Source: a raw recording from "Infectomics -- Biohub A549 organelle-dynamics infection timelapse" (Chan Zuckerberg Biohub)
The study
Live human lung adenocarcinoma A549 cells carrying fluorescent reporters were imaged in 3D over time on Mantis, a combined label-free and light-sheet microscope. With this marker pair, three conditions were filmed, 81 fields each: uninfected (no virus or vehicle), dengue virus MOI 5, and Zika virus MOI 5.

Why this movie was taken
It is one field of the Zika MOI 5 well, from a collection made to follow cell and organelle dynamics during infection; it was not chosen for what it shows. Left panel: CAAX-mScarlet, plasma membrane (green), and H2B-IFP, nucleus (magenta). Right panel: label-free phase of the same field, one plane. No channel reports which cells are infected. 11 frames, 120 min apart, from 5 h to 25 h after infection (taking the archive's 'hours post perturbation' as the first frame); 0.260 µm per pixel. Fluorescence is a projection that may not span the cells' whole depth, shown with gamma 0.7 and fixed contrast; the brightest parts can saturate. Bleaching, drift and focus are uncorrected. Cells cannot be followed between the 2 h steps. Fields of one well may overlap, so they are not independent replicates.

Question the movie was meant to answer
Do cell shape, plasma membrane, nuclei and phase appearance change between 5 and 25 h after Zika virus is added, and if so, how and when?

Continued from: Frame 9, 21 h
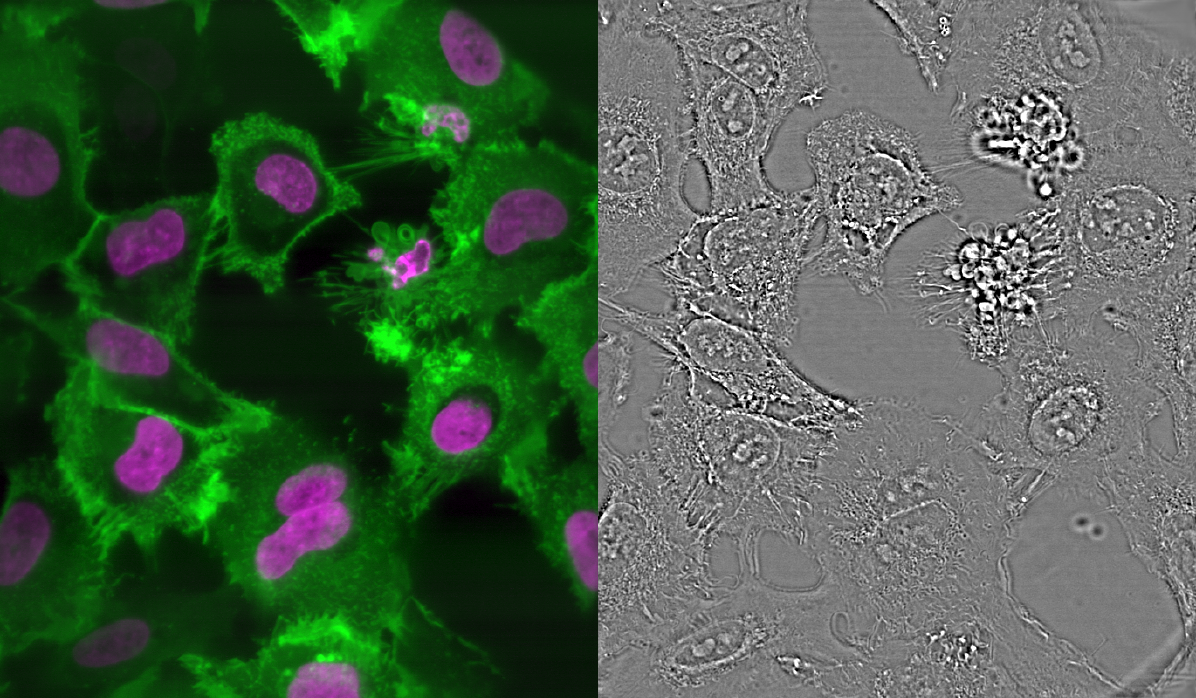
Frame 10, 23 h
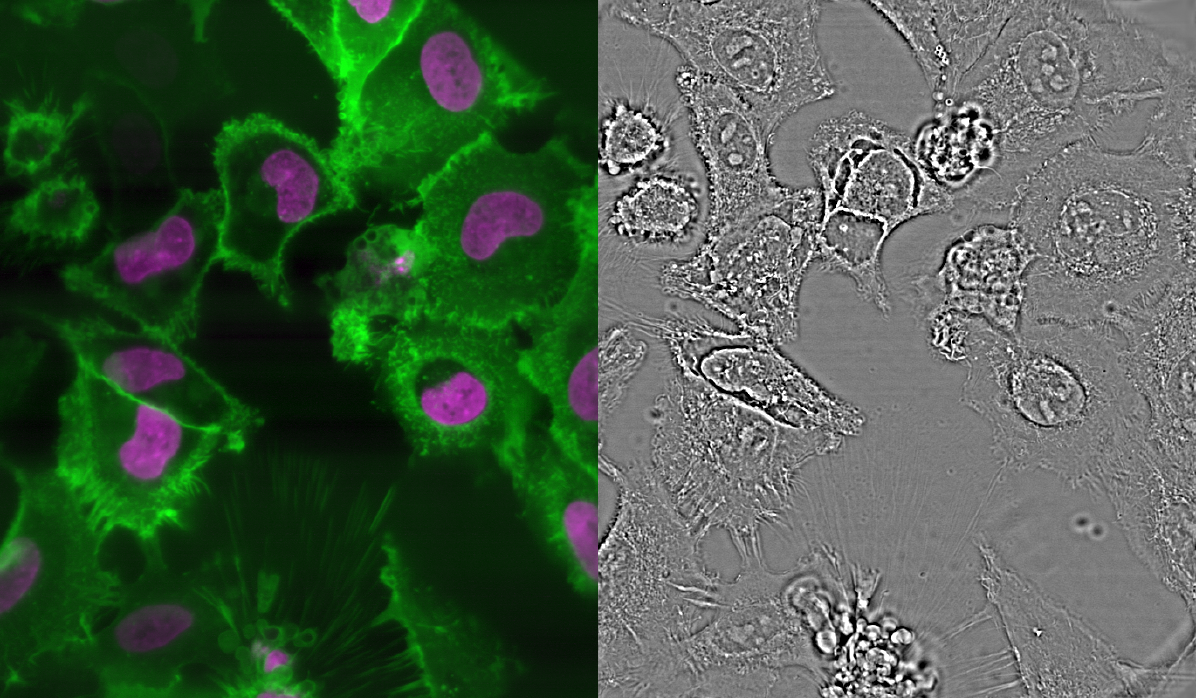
More cells are dying: the cell or cells with the paired nuclei have collapsed, probably by apoptosis. A fan of CAAX-lined retraction fibres marks the lost footprint, leading to refractile blebs with small, compact H2B pieces. One collapse fits a binucleate cell, but the pair had a membrane boundary until 15 h and may be two daughters dying together; the adjoining bottom cell may also have contributed. The bright-nucleus corpse has lost about four fifths of its H2B signal and much of its refractility, probably through late breakdown or by lifting out of the projected depth, while neighbours on the right spread smooth edges around it.

At left, a flat cell has been replaced by two similar rounded, spiky bodies. They are probably new daughters: they are matched in size, tethered all round by retraction fibres as mitotic cells are, and each holds a small condensed H2B spot, with the rest probably outside the projected depth. The scant H2B does not fully exclude dying cells.

Survivors show more nuclear deformation. The mid-field and lower-right nuclei curve around enlarged CAAX-poor zones, and the right-hand nucleus is bending too. In the mid-field cell, phase shows two sharply bounded compartments about 12 to 15 µm across, one enclosing the nucleus and its zone. Vacuoles, gathered organelles or virus-remodelled ER could press on these nuclei, but earlier bays reversed and infection remains unproven.

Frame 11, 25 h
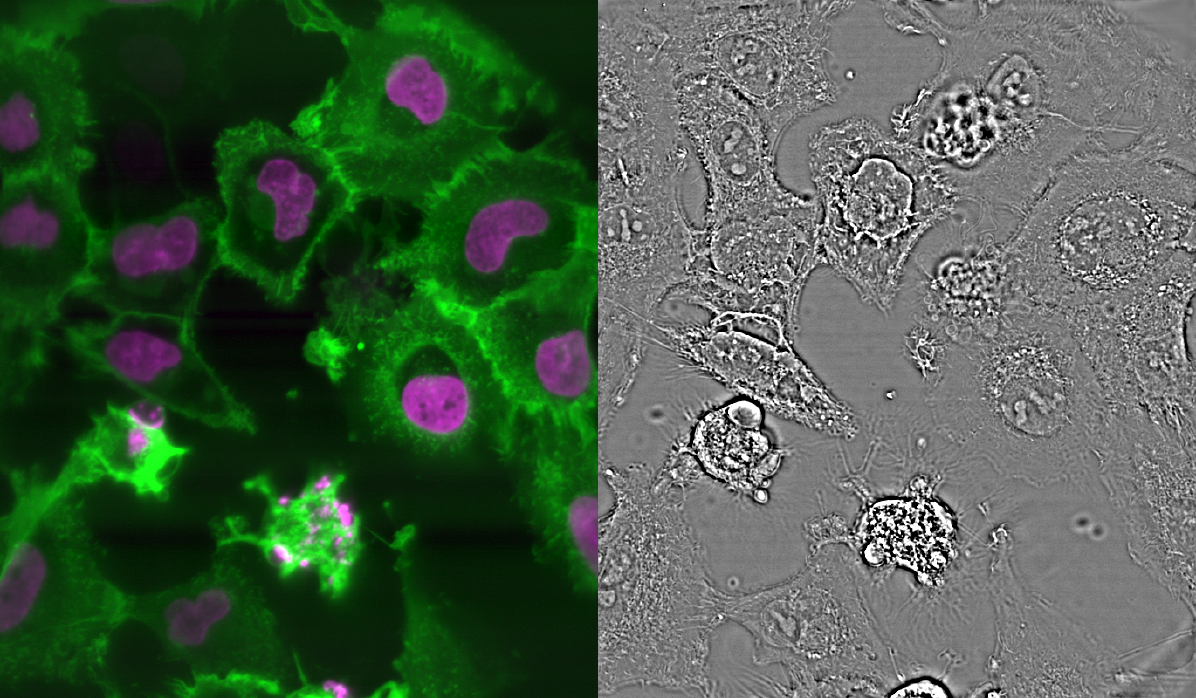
Death and renewal now run side by side. The lower-left cell, which had contracted since 17 h, has collapsed, probably by apoptosis: its kidney-shaped nucleus is now small H2B pieces, including a rim around an H2B-poor hole, inside a shrunken, CAAX-dense, refractile body. Its neighbour above, one of the two granular stacked cells, stays spread and intact, as does the other. A second fragmented body lies where retraction fibres fanned out at 23 h, and a third compact body with condensed H2B sits at the field's lower edge. These are probably remains of the paired-nuclei and adjoining bottom cells, one of them recoiled some 30 µm along the fibres, though a newly dying cell is possible.

The two rounded bodies at left have flattened into neighbouring cells with intact, similar nuclei, so recent division is now well supported.

The lower-right nucleus has rounded up although its CAAX-poor zone persists. The mid-field nucleus has instead become still more lobed, now filling 88% of its convex outline against 98% at 19 h, and the right-hand nucleus has bent progressively, from 97% to 90%. In the mid-field cell one sharply bounded phase compartment, about 13 µm across, still surrounds the nucleus while the lower one has lost its outline. Here, unlike earlier, deformation has persisted for several hours.

Deaths visible from 21 h fit Zika cytopathology, but only comparison with uninfected fields could attribute them.

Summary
A549 cells hold their shape through a balance of actin-driven protrusion, adhesion, contractility and nuclear mechanics. From 5 to 15 h this balance shifted but held: compact cells spread, links formed and broke, membrane ruffles turned over, and notches or bays in several nuclei appeared and reversed. Cells were also cycling: a probable prophase cell at 5 h was two daughters at 7 h, a probable prometaphase rosette appeared at 9 h, and two rounded bodies at 23 h were neighbouring cells at 25 h. A refractile, probably already dead body passed through at 9 to 13 h. From 17 to 19 h some cells contracted; one gained ring-like CAAX profiles and a pinched nucleus, and its upper neighbour's nucleus budded. At 21 h both had collapsed into blebs with fragmented H2B, most likely by apoptosis. The cell or cells with the paired nuclei, daughters of the 5 h division, had collapsed by 23 h and the lower-left cell by 25 h; the bottom cell probably died too. Survivors kept spreading, but some nuclei became increasingly lobed or curved. Zika could drive the deaths and deformation, but no infected cell was identified.

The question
Partly. Cell shape and plasma membrane change throughout, mostly reversibly until 15 h, with contraction and ring-like profiles at 17 to 19 h and blebbing collapse from 21 h. Nuclei deform and recover early (9 to 13 h); fragmentation appears at 21 to 25 h, alongside progressive bending in some survivors. In phase, coarse granules rise at 17 h in two left cells and persist without either dying, whereas refractile, blebbing bodies mark the late collapses. The movie shows what changes and brackets the first collapses to 2 h. It does not show that Zika causes them. In three uninfected fields of the same experiment, clear collapse was rare from 15 to 25 h (one or two adjacent cells, at 17 h), while two other fields of this Zika well showed several collapses from 17 h and a single one at 25 h. That direction fits virus-related death, but there is one well per condition, fields may overlap, the uninfected fields were generally denser, and they also contain lobed or notched nuclei. Spontaneous death and light stress remain open.

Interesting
1. Surface and nuclear changes preceded two collapses (19 to 21 h): ring-like CAAX profiles with a pinched nucleus in one cell, and a budded nucleus in the other. They are perhaps early apoptotic steps. The sequence is fairly clear, but its predictive value is weak from two cells, and other lobed nuclei survived. Faster imaging with a caspase-3/7 reporter, with and without caspase inhibition, would test it.

2. Nuclei bend around CAAX-poor zones. An early bay vanished by 13 h, but the mid-field nucleus went from a nearly convex outline at 19 h (98% of its hull filled) to 88% at 25 h, beside a sharply bounded phase compartment. Zika concentrates ER beside the nucleus in other cells (PMC10754076), so organelles or virus-remodelled ER may push on chromatin, but cytoskeletal force, limited projection depth or ordinary variation could explain this; confidence is low to moderate. An ER reporter, staining for Zika NS3 or double-stranded RNA, full-depth imaging and larger uninfected samples would separate these.

3. The bright-nucleus corpse lost about four fifths of its H2B signal by 23 h and nearly all by 25 h, while intact nuclei nearby changed little and neighbours spread beside it. At 25 h a vesicle-filled body overlaps the upper-right survivor, possibly an engulfed corpse. Clearance is a guess; membrane breakdown or lifting out of the projected depth could equally explain the loss. A pH-sensitive corpse label, a membrane-integrity dye and phagocytosis inhibitors would distinguish them.

